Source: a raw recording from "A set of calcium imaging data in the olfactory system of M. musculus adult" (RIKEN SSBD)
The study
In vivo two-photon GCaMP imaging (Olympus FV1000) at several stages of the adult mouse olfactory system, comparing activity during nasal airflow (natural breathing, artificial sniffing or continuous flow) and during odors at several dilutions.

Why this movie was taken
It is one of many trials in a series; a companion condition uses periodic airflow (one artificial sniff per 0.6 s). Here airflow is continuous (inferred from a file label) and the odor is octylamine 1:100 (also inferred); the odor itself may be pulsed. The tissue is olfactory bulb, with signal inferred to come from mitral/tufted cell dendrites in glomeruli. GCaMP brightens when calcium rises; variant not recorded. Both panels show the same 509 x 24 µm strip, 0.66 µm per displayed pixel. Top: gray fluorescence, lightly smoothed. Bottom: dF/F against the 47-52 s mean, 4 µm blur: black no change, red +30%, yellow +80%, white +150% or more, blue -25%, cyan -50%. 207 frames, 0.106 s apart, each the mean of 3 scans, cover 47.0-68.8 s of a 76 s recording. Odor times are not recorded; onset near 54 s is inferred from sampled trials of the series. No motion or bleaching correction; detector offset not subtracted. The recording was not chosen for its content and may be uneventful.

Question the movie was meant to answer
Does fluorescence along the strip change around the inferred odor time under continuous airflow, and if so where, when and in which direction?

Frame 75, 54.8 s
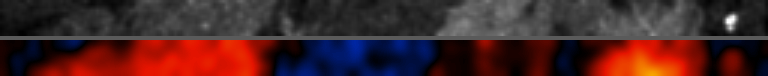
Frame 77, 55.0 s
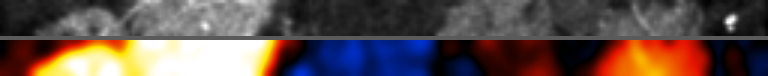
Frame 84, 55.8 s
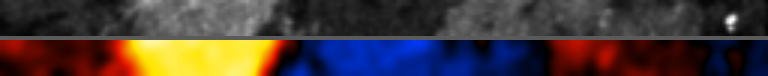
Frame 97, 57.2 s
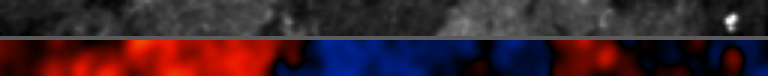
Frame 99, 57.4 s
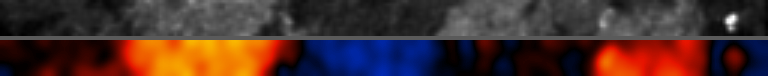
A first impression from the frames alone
One glomerulus gives a strong onset burst, weak counter-phase pulses, then a larger, lasting offset plateau. Seen: the dome rises with its larger neighbour to about 125% at 55.0-55.1 s and falls to about 10% by 55.8 s. It then peaks only between the neighbour's pulses (about 20-29%). After the neighbour goes silent near 61 s, it holds 20-27% (40-50% at its brightest) until about 62.3 s and fades by about 65 s. Its edge at the cleft stays sharp. The repeat trial is noted to show the same offset combination. Established: offset responses are reported in juxtaglomerular cells of the mouse bulb. Inference: a switch from in-phase to counter-phase within the first cycle, in a whole tuft domain, is more than adaptation. It suggests strong feedforward or presynaptic inhibition that locks on after the first pulse and is released in each gap, or receptors that respond when odor is withdrawn. The plateau outlasts the neighbour's undershoot, so simple release from that neighbour is not enough.

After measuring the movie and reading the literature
Glomerulus bursts, falls silent, reactivates when odor ends
In a mouse's smell center, one cluster of nerve endings fires strongly when an odor arrives, falls nearly silent for about a second, then answers weakly between its neighbor's pulses, and stays active after the odor appears to end: steadily under constant airflow, but once per sniff under pulsed airflow.

No blank, odor sensor, other duration, concentration or sensory-axon movie was available, so every cause below is untested, and all four trials are one site and one odor.

The event is real. The small dome-shaped tuft domain beside the large glomerulus rises with it to about 138% at 55.04 s, then falls to baseline while the neighbor keeps pulsing. From about 57 s it returns weakly, and once the neighbor stops near 60.8 s it rises to about 30% until 62.4 s, fading by about 65 s. With the strip above it subtracted, the plateau is 16.4 units against 8.8 during late odor and a baseline range of -1.7 to +2.5. Image shifts of 3 pixels give at most 2.7 units, and frame averaging cannot make events this long.

Two parts of the first reading need correcting. The dome does not change to counter-phase within one cycle: it is first silent for about a second, in 4 of 4 trials after surround subtraction. And the counter-phase pulses under continuous flow are weak; the tissue above oscillates too, leaving 1.8 units against 14.9 in the neighbor. A fixed delay fails.

Burst, silence and post-odor activity repeat in 3 of 3 other movies. The plateau exceeds the in-odor level in 2 of 4 trials, both with continuous flow. In 2 of 2 periodic trials the dome instead pulses with every sniff to the end of the record. In the raw dome these pulses lag the neighbor by 130-173 degrees in 12 of 12 windows, against -11 to +38 before odor, and are about twice as large. Surround subtraction makes the rise look ninefold, which I do not claim, and at full weight it leaves the pre-odor phase too faint to compare in one trial.

That link to airflow is the most useful clue. I infer that something in the nose still drives the dome, most simply residual octylamine acting on a sensitive glomerulus that strong odor had held down. Sensitive M/T glomeruli can respond less at high concentration (PMC11908152), and lower concentration delays M/T responses (PMC4672005). The fast start of the plateau speaks against slow clearance alone. Synaptic rebound with recovered airflow drive, or odor-specific inhibition of sensory neurons, remains possible.

Nearest known is PMC13066794: lasting, inverted post-odor patterns in mouse M/T glomeruli. What is left is one glomerulus combining burst, silence and a post-odor response whose form differs with airflow. The source paper could not be found or read, so it may show this. I score it a new case of a known kind.

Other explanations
1. Synaptic OFF response or rebound after release of inhibition, with the restored dome following ordinary airflow input (about 25%). For: fast start when the neighbor stops; OFF responses are known; raw airflow-locked drive exists before odor and only about doubles after it. Against: post-odor pulses have a different phase from the pre-odor ones in 2 of 2 periodic trials. Release from this neighbor alone is insufficient: its undershoot ends by about 64 s in the main movie. Release from unseen glomeruli is not excluded.
2. Sensory neurons inhibited by, or responding to withdrawal of, octylamine (about 12%). For: signal fills the tuft; glutamate imaging shows MT suppression mostly mirrors input (PMC8059884). Against: the first burst is strongly excitatory; no input imaging in these movies.
3. Dome follows its neighbor with a fixed delay: rejected for the whole time course. Best fixed-lag correlation 0.35-0.47 in 4 of 4 trials; main-movie residuals -86 (silent phase) and +56 (plateau), a check. A fixed lag does describe the late in-odor pulses.
4. Movement, focus, noise or bleaching: very unlikely (under 3%).
5. Out-of-focus light: explains much of the continuous-flow in-odor oscillation, and possibly part of the pre-odor airflow signal, but not the plateau (surround +0.3 vs dome +16.7 units).

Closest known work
PMC13066794 (opened, passages read): nearest. Two-photon imaging of mouse M/T glomerular dendrites; odor offset evokes long-lasting OFF patterns anticorrelated with ON patterns, in nearly exclusive ensembles. Same: M/T glomerular activity lasting seconds after offset. Left as new: one glomerulus with both a large ON burst and a post-odor response, whose form differs with controlled airflow.
PMC11908152 (opened): M/T glomeruli whose response falls at high concentration, linked to sensitivity and modelled by inhibition. Differs: no within-trial burst, silence and return in the passages read.
PMC8059884 (opened): glutamate input shows onset transients, facilitation, slow return after offset and biphasic patterns; suppression largely mirrors input. Differs: glutamate sensor, no such combination in passages read.
PMC3578271 (opened): OFF responses in single juxtaglomerular cells, timed to odor end. Differs: somata, not a tuft domain.
PMC6397952 (opened): M/T cells selective for concentration increments or decrements across sniffs. Differs: spikes in single units.
PMC4672005 (opened): delayed M/T responses at lower concentration.
PMC8127944 (opened) and PMC4219419 (opened, a check, no match): no equivalent found.

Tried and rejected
Against my reading:
- The roughly ninefold amplitude rise (7.7, 9.3 vs 0.8, 1.1) is inflated: subtracting a surround in near-opposite phase adds to the dome after odor and cancels it before. The raw rise is about twofold (4.9 vs 2.5; 7.9 vs 3.8).
- With full subtraction the pre-odor phase in one periodic trial is scattered (-134 to +133 deg), so the phase shift cannot be shown there; it holds raw and with half subtraction.
- The plateau exceeds the in-odor level in only 2 of 4 trials.
- In-odor counter-phase is not constant: raw lag falls to 73 and 35 deg in the last in-odor window of the periodic trials.
- The dome is not unique: the region at x 620-690 shares the late post-odor phase (r 0.83, 0.70); the cleft's correlation is inconsistent (-0.49, 0.62), a check.
Rejected: fixed-delay follower; drift or focus; 'switch to counter-phase within the first cycle'.
Processing: each frame is the mean of 3 scans (0.106 s), so lags are good only to about one frame and 0.6 s cycles have under 6 samples. The 4 um blur and dF/F palette affect the decoded percentages, so timing and shape rest on the gray panel too. The gray panel's display black level inflates percentages and was used in units only. Averaging cannot create a 1.4 s plateau, the 1 s silence or a phase change between windows of one movie. The record starts at 47 s and stops at 68.8 s, so full recovery is not seen. The last pre-odor window in a check overlaps onset and was excluded. Shuffle p values ignore autocorrelation.

